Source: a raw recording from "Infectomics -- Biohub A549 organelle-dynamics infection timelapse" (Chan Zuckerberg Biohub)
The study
Live human A549 lung adenocarcinoma cells carrying fluorescent reporters were imaged in 3D over time on Mantis, a combined label-free and light-sheet fluorescence microscope. Three conditions were filmed with this marker, 81 fields each: uninfected (well B2), dengue virus at MOI 5 (B3) and Zika virus at MOI 5 (B4).

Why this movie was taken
It is one dengue field (well B3) of a systematic collection on organelle dynamics during infection; it was not chosen for what it shows and may be uneventful. Left panel: fluorescence, green = CAAX-mScarlet (plasma membrane), magenta = H2B-IFP (nucleus). Right panel: label-free phase of the same field, one plane. There are 11 frames, 120 min apart, from 5 to 25 h after infection (taking the archive's 'hours post perturbation' as the first frame); 0.260 µm per pixel. Fluorescence is a projection that may not span the cells' whole depth, shown with gamma 0.7 and fixed contrast; the brightest parts can saturate. No correction for bleaching, drift or focus was added. No channel reports which cells are infected. Fields of one well can overlap, so they are not independent replicates.

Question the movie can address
What, if anything, changes in the cells' membranes, nuclei, shape, number and label-free appearance over this period after dengue virus was added?

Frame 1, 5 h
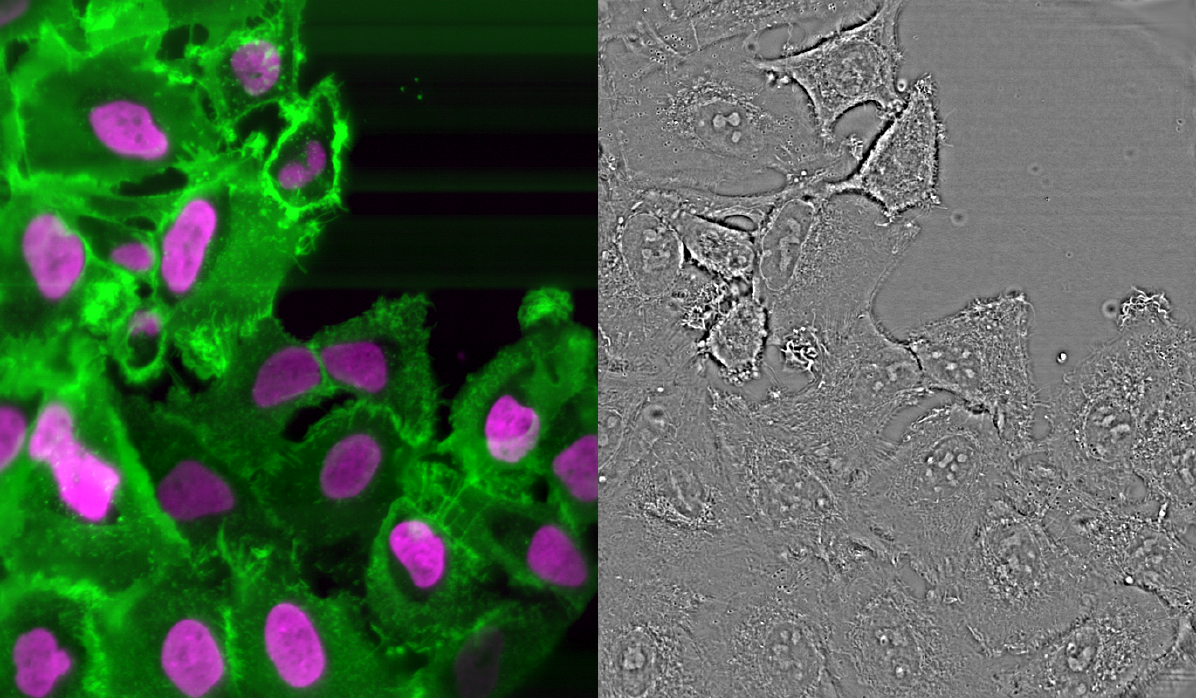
These A549 cells, from a human lung epithelial tumour, form a spreading, adherent sheet. Prenylated CAAX-mScarlet marks their plasma membrane, and H2B-IFP is built into nucleosomes, so it reports chromatin shape and division. Dengue virus is known from other work to enter by endocytosis, fuse from endosomes and copy its RNA in remodelled ER membranes, with new virions typically released from about half a day onward. Neither marker labels virus or ER, so the movie can reveal only downstream effects on shape, division, adhesion and survival, plus granularity in the label-free phase.

At 5 h the sheet looks largely healthy. Most cells are flat and in contact, with smooth interphase nuclei, distinct nucleoli in phase and fine membrane protrusions at their borders; none is clearly in mitosis. Two neighbouring nuclei separated by a thin membrane may be recent sisters. The sheet borders open substrate into which cells could spread.

A few cells near this edge and within the sheet are smaller and more compact, with strong phase borders, bright membrane rims and small or bilobed nuclei. Dense, ruffled membrane clumps lie beside some of them. They are probably poorly spread or stressed, but so early this cannot be attributed to dengue; culture heterogeneity is equally plausible.

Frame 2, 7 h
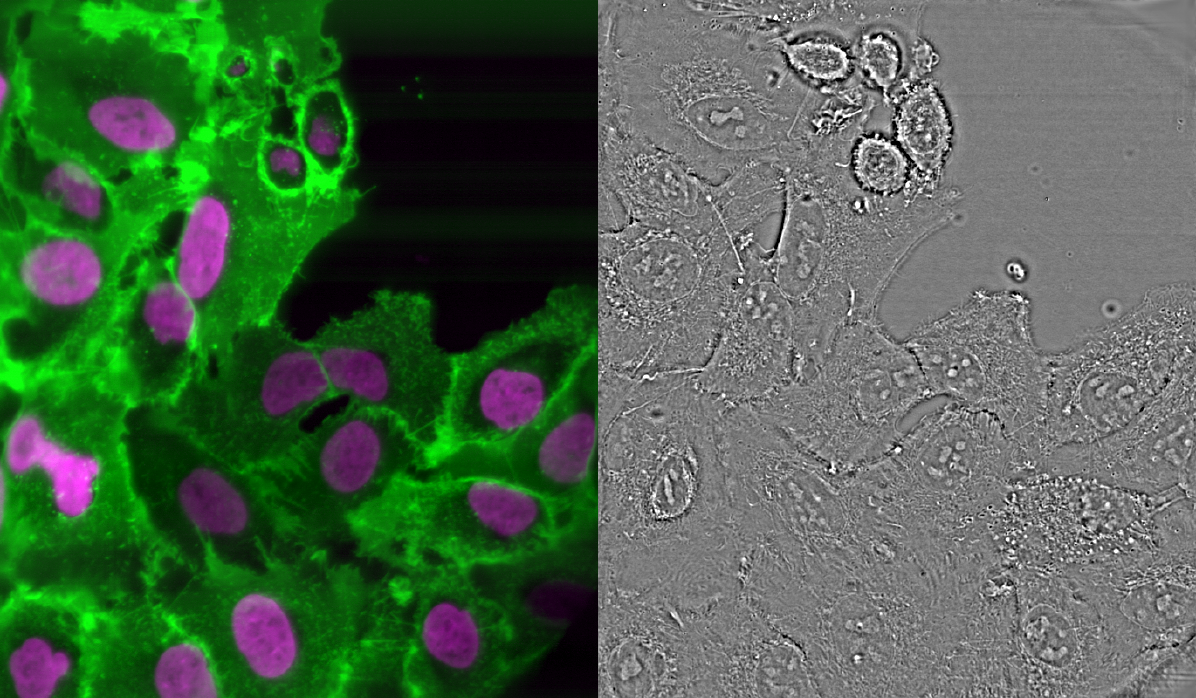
The compact cells have changed how strongly they adhere. At the free edge, the two angular cells seen at 5 h have been replaced by four rounded ones with refractile borders, strong CAAX rims and thin membrane strands. Their nuclei look small and dim, and in two of them H2B shows only as slivers, probably because these tall cells rise out of the projection. Retraction with neighbours crawling in could explain four cells where two lay; so could division of both, since daughters stay rounded with small nuclei. No aligned or separating chromosomes were caught, so neither is settled, and cell death is not established.

Within the sheet, the two compact cells have probably respread in place: two flat cells with larger, similarly dim nuclei lie there now, and the number of nuclei around them is unchanged. Such recovery within two hours weakens the idea that they were irreversibly damaged.

Meanwhile the large edge cell has pushed a broad lamella beneath or beside the cluster, and another edge cell has flattened as its ruffled clump disappeared. The paired nuclei remain together. Much of the sheet thus looks healthy and motile; nothing here is specific to dengue.

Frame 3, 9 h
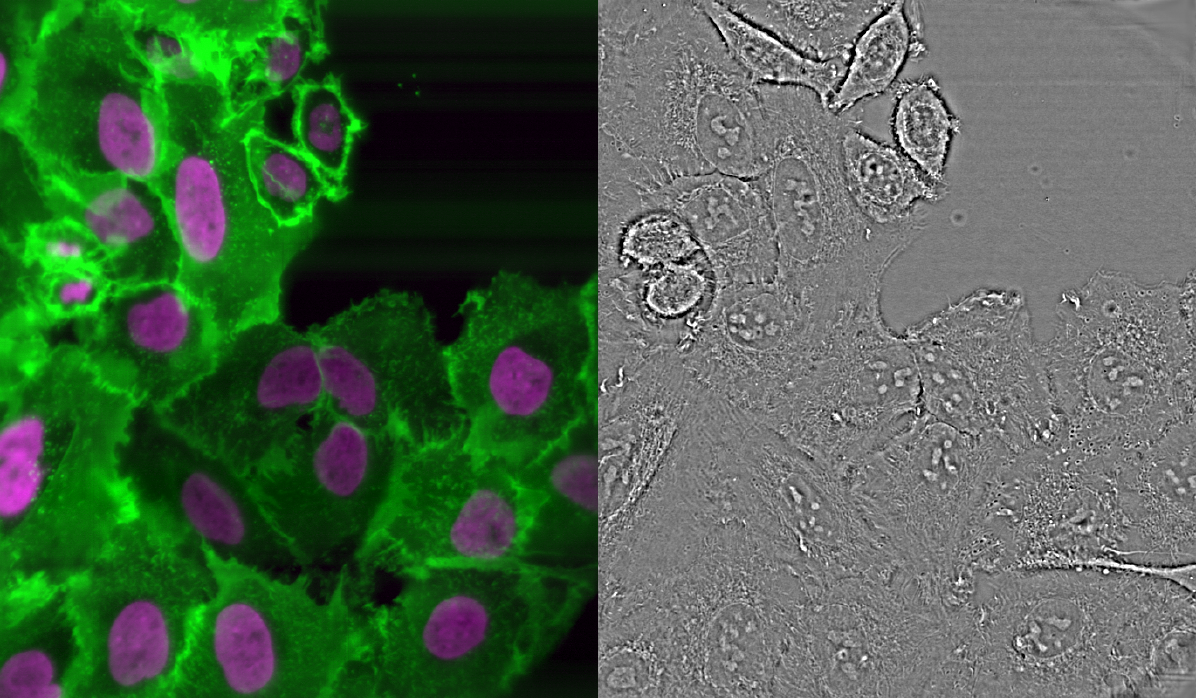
One cell in the crowded part of the sheet has probably gone through mitosis. At 7 h it was flat with a large, smooth nucleus; now two rounded, refractile cells sit side by side there, each with a small, compact bar of H2B chromatin and a strong CAAX rim. This fits late telophase or cytokinesis, when chromosomes are still condensed and the daughters have not respread. Two cells shrinking together in apoptosis is less likely, but the next frame should test it. If it is division, at least this cell still cycles at 9 h, whether or not it is infected.

The rounded edge cells have become angular or spindle-shaped, with pointed attachments, so they are regaining adhesion. All four now show a small, intact H2B nucleus of about 100 µm², half the area typical of this sheet, although part may lie outside the projection. This supports reversible rounding, by retraction or recent division, over death. Elsewhere, the gap below the paired nuclei has narrowed as neighbouring membranes spread into it, and the strongly granular cell near the opposite side now looks flatter and less granular. No dengue-specific damage is evident.

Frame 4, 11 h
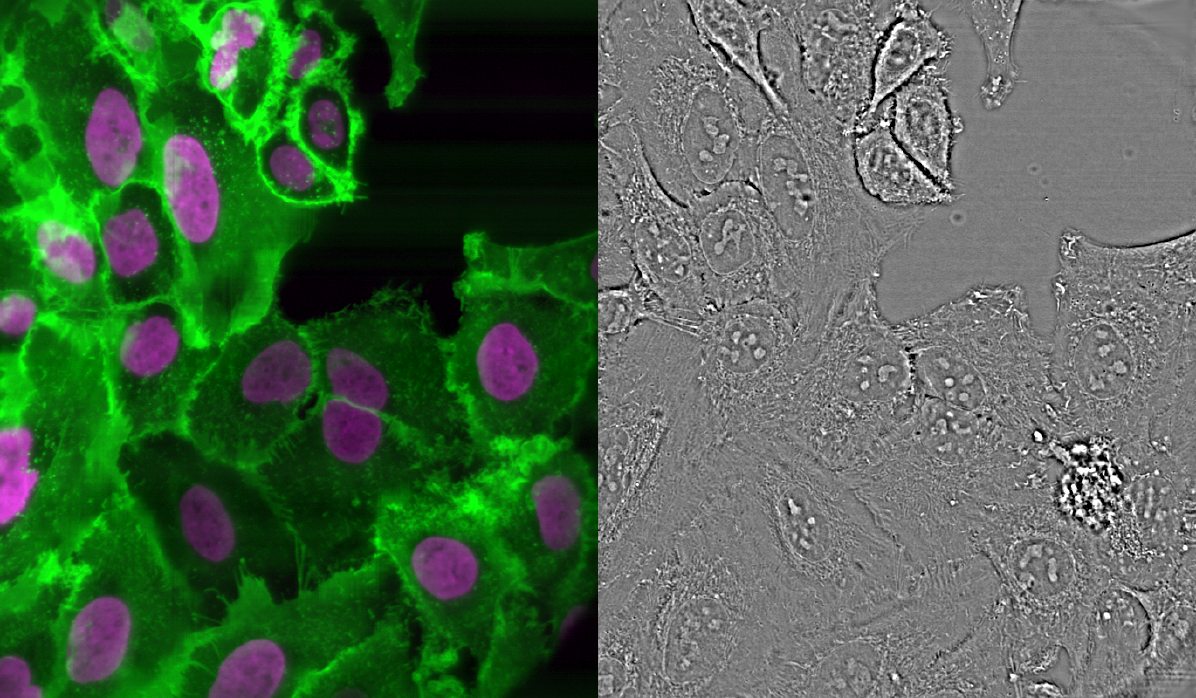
The division suspected at 9 h is now well supported. Where the two rounded cells sat, two cells carry larger, decondensed H2B nuclei, and the clearer one is flat and shows nucleoli in phase. Its likely sister, cut by the frame's edge, is still compact. The likely daughters have rebuilt interphase nuclei within two hours, and at least one has respread, which argues against paired apoptosis.

The paired nuclei have moved apart, and the one nearer the gap now abuts the nucleus below it across a thin membrane. Such partner changes weaken the idea that they were recent sisters.

The small edge cells have tightened into a cluster with straight shared borders, and beside them a cell with a lobed but continuous nucleus has come into view, so its nucleus was probably misshapen before it arrived. A cell at the opposite side of the gap has extended a concave, tension-like edge.

A coarse, refractile clump has appeared over the sheet. Neighbouring nuclei remain smooth, and no condensed chromatin coincides with it, so it is probably dead-cell material that settled there, although a dying cell partly outside the projection is possible. Dengue cannot be implicated from one clump.

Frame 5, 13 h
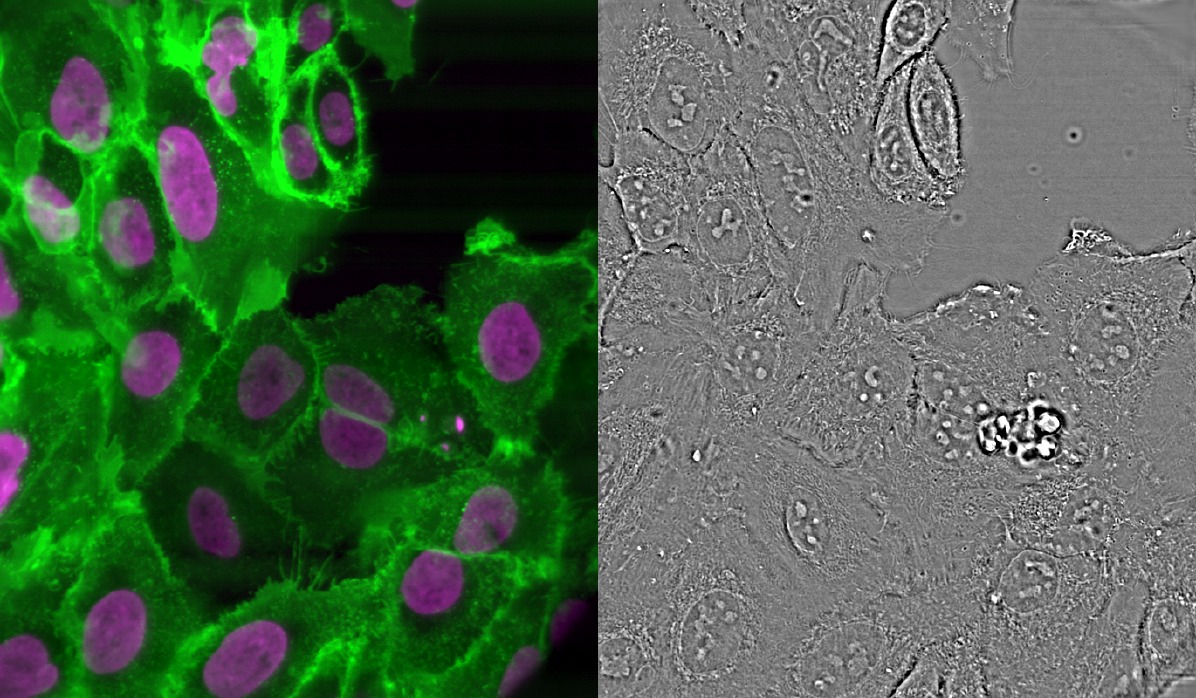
The clump over the sheet now looks like the remains of a dead cell. It has resolved into rounded, refractile, bleb-like bodies, and a few small, bright H2B specks lie among them, which fits the condensed, fragmented chromatin of apoptosis. This strengthens the dead-cell reading at 11 h, when no condensed chromatin was visible. The clump has shifted across the sheet while the nuclei beneath stay smooth, so it is probably riding on living cells. Where and why that cell died is not visible, and one death does not implicate dengue.

The living cells keep closing ranks. Near the paired nuclei, the small hole between neighbours has sealed, with fine CAAX protrusions meeting along the junction. Under the clump's former position, one cell's nucleus has moved up against its neighbour's, and the dense membrane there has thinned.

The edge-cluster cells have changed from angular to elongated and lie side by side, still compact but with intact nuclei. No sheet-wide rounding or nuclear damage has appeared by 13 h.

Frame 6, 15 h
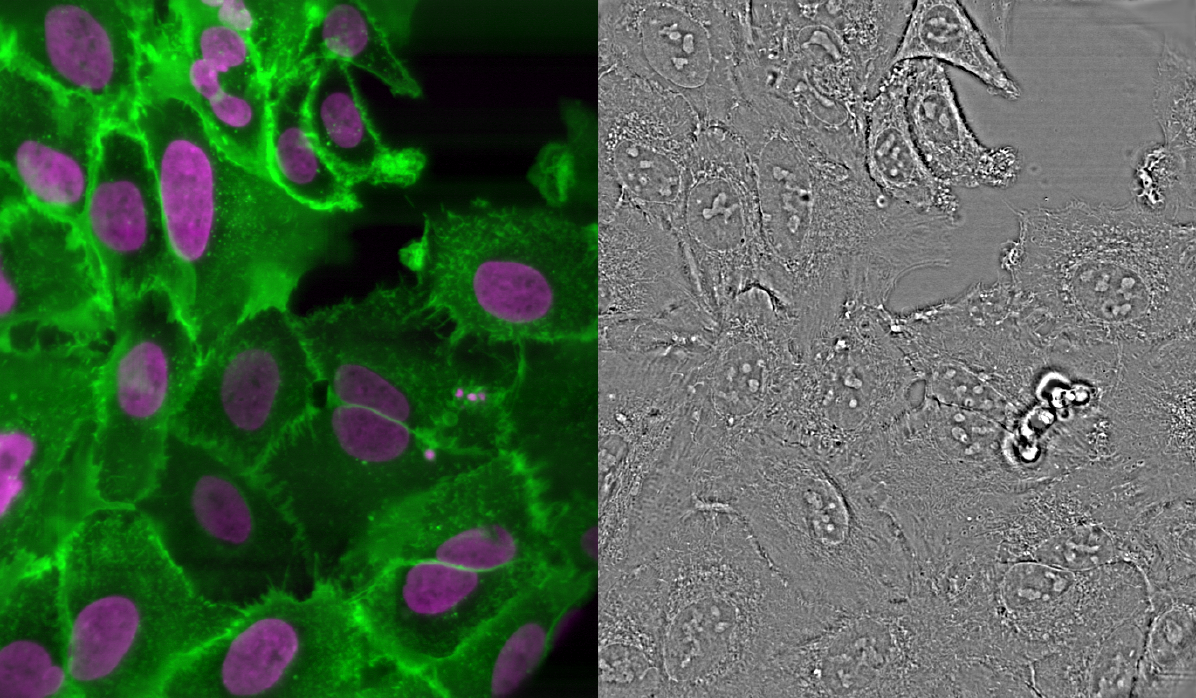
The sheet is still closing the gap by active migration. The large edge cell that held a concave, tension-like border has advanced into the open space: its nucleus has moved toward the gap and turned, its front is now a convex lamella fringed with fine CAAX protrusions, and thin strands behind it look like retraction fibres. Another cell has begun to enter from the far side behind a ruffled membrane clump. The compact edge cells are also reaching outward, one with a pointed process and one with a ruffled tip, so their long retraction looks increasingly like variable adhesion, not progressive death.

Junctions remain dynamic: a small opening has appeared beside the paired nuclei, so sealing there is not permanent.

In the crowded region, the lobed nucleus seen since 11 h is still a chain of connected lobes, as it was at 13 h. A shape that lasts at least four hours points to a standing nuclear abnormality more than a brief squeeze, though steady crowding could also hold it; its H2B lacks the bright, compact fragments of apoptosis.

The dead-cell remains have stretched into a chain over still-smooth nuclei. Nothing dengue-specific is evident at 15 h.

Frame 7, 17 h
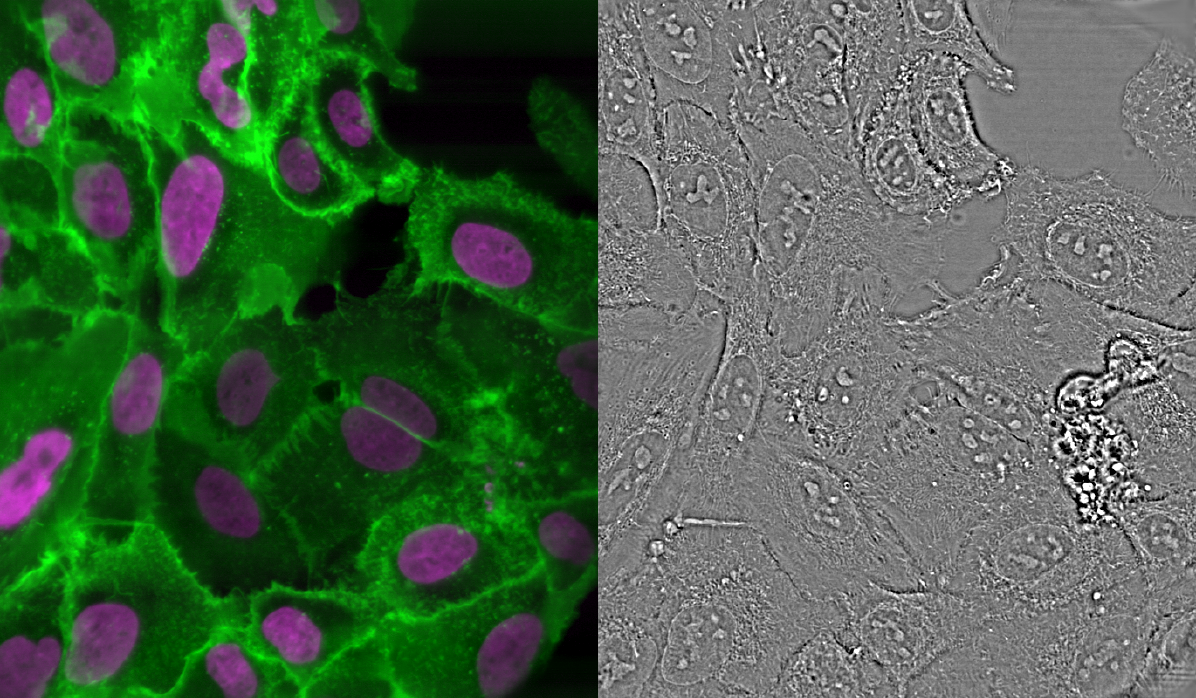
The sheet is bridging its gap. The large edge cell has kept advancing, its nucleus moving with it, until its lamella touches the compact cluster. This splits the open space, leaving a small pocket below crossed by fine CAAX strands. The far-side cell has flattened into a broad lamella as its ruffled clump disappeared. Actin-driven spreading is therefore probably intact in these cells.

Near the lower border, where one large nucleus lay at 15 h, two smaller, smooth nuclei sit in adjoining cells separated by a CAAX-rich boundary. A division completed between frames is likely, although no mitotic figure was caught and a neighbour could have crawled in.

The dead-cell remains have moved and now include a foamy mass of small vesicles with dimmer H2B specks, consistent with continuing breakdown. Neighbours might be engulfing pieces, but no uptake is visible. The lobed nucleus remains connected and unfragmented, further weakening an apoptotic reading. Living cells still show no dengue-specific change at 17 h.

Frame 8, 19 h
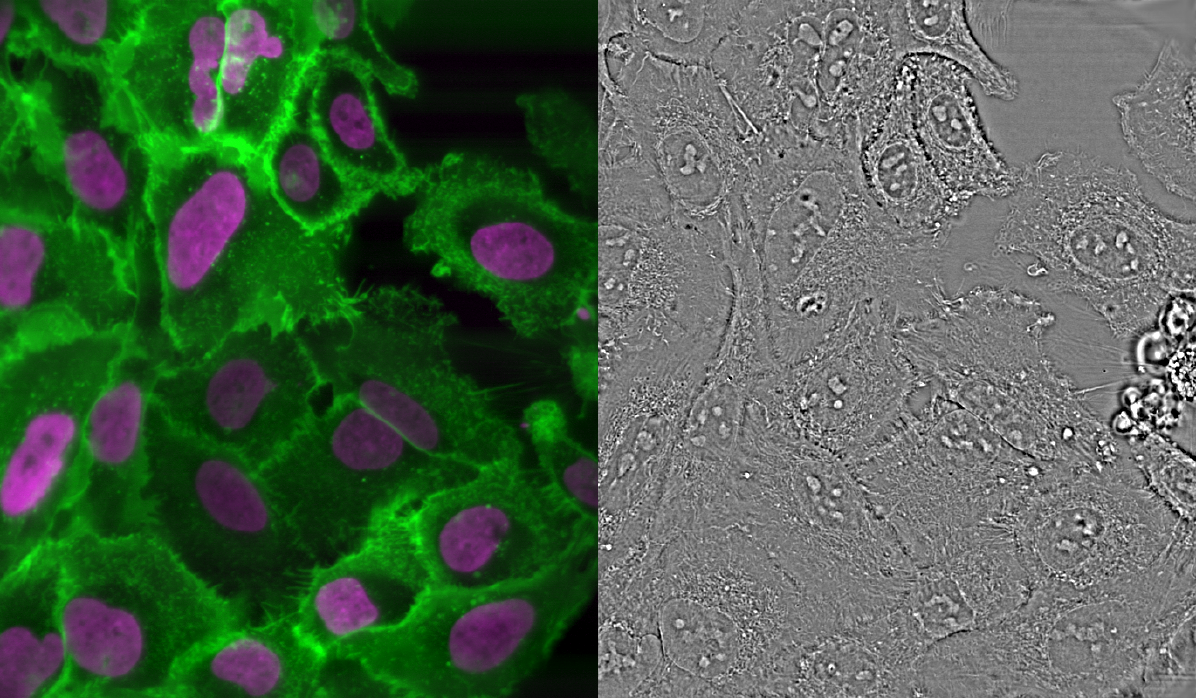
The sheet has lost part of the bridge it was building. The large edge cell has pulled away from its neighbours below, leaving open substrate between them, while its margin still reaches the compact cluster through fine protrusions. The lower contact was therefore temporary and the cluster contact has so far held. The edge cell's nucleus remains smooth and its margin ruffled, and the sheet cells now end in free borders with fine CAAX protrusions. Long, straight strands crossing the new gap are probably retraction fibres. Contractile pulling or active migration could break these junctions; cell death is not needed to explain it. The dead-cell remains have shifted toward the frame's edge, perhaps carried by moving cells.

A second lobed nucleus has moved in beside the first, with a CAAX-rich boundary between them. Both retain continuous H2B, and nucleoli are visible in phase. They could belong to sisters of an abnormal division, but crowding could also deform them.

The possible daughters near the lower border have separated, leaving their relationship unproven. A round, refractile body beside one large nucleus could be a vacuole or engulfed debris. None of this is specific to dengue.

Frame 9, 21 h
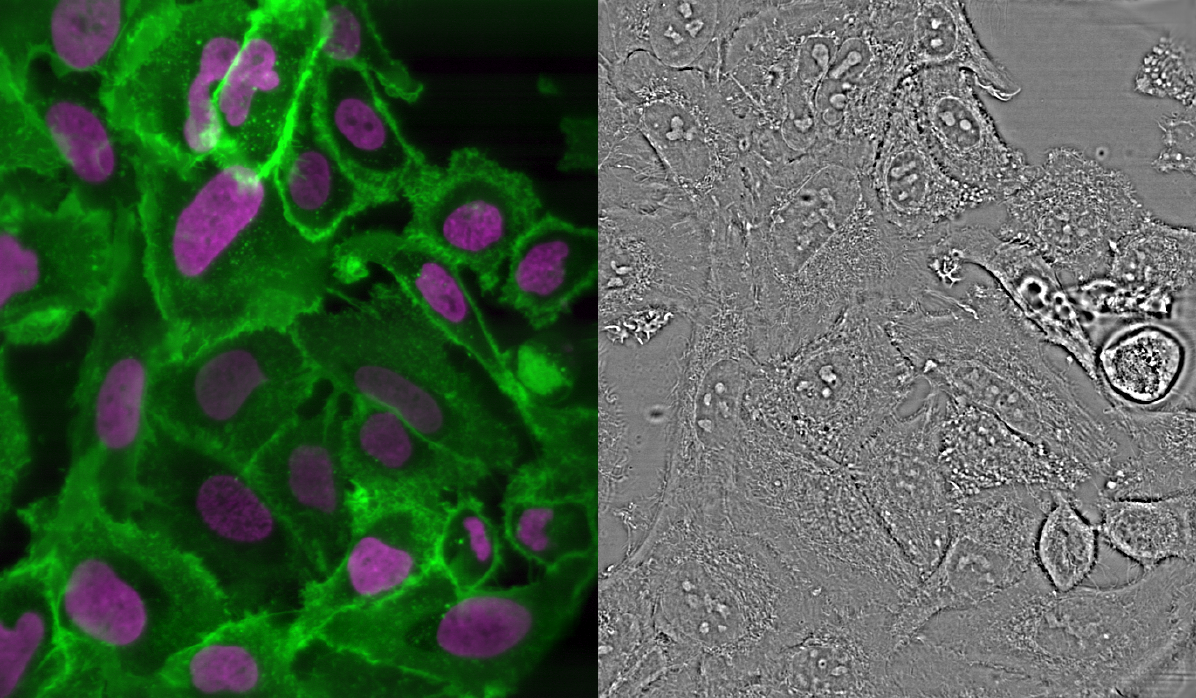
Cells are still dividing in this field at 21 h. One interior cell has probably entered prophase: its H2B has condensed into coarse threads across a full-sized nucleus, its nucleoli can no longer be made out in phase, and neighbouring nuclei keep their smooth texture. In three other places, two smaller nuclei now occupy the territory of one larger nucleus: in the big edge cell, in one of the paired cells of the sheet's interior, and in the lower part of the sheet. In the edge cell, a 290 µm² nucleus has given way to two of about 160-180 µm², each in its own CAAX-bounded cell and with roughly half the earlier H2B signal. The lower pair is compact and refractile, with small nuclei, one narrow and bar-like, as in newly exiting mitosis. No separating chromosomes were caught, so incoming neighbours remain possible, especially beside the gap.

A spindle-shaped cell with a ruffled tip now spans much of the gap, beside the dead-cell remains. Next to it lies a rounded, strongly refractile body, CAAX-bright but without a clear nucleus. It could be a dying cell or one whose nucleus lies outside the projection.

On the opposite side, the cell with the brightest H2B has left its place and neighbours have drawn apart, exposing substrate; migration or contraction explains this without death. The lobed nuclei remain unfragmented. No widespread dengue-specific damage is evident.

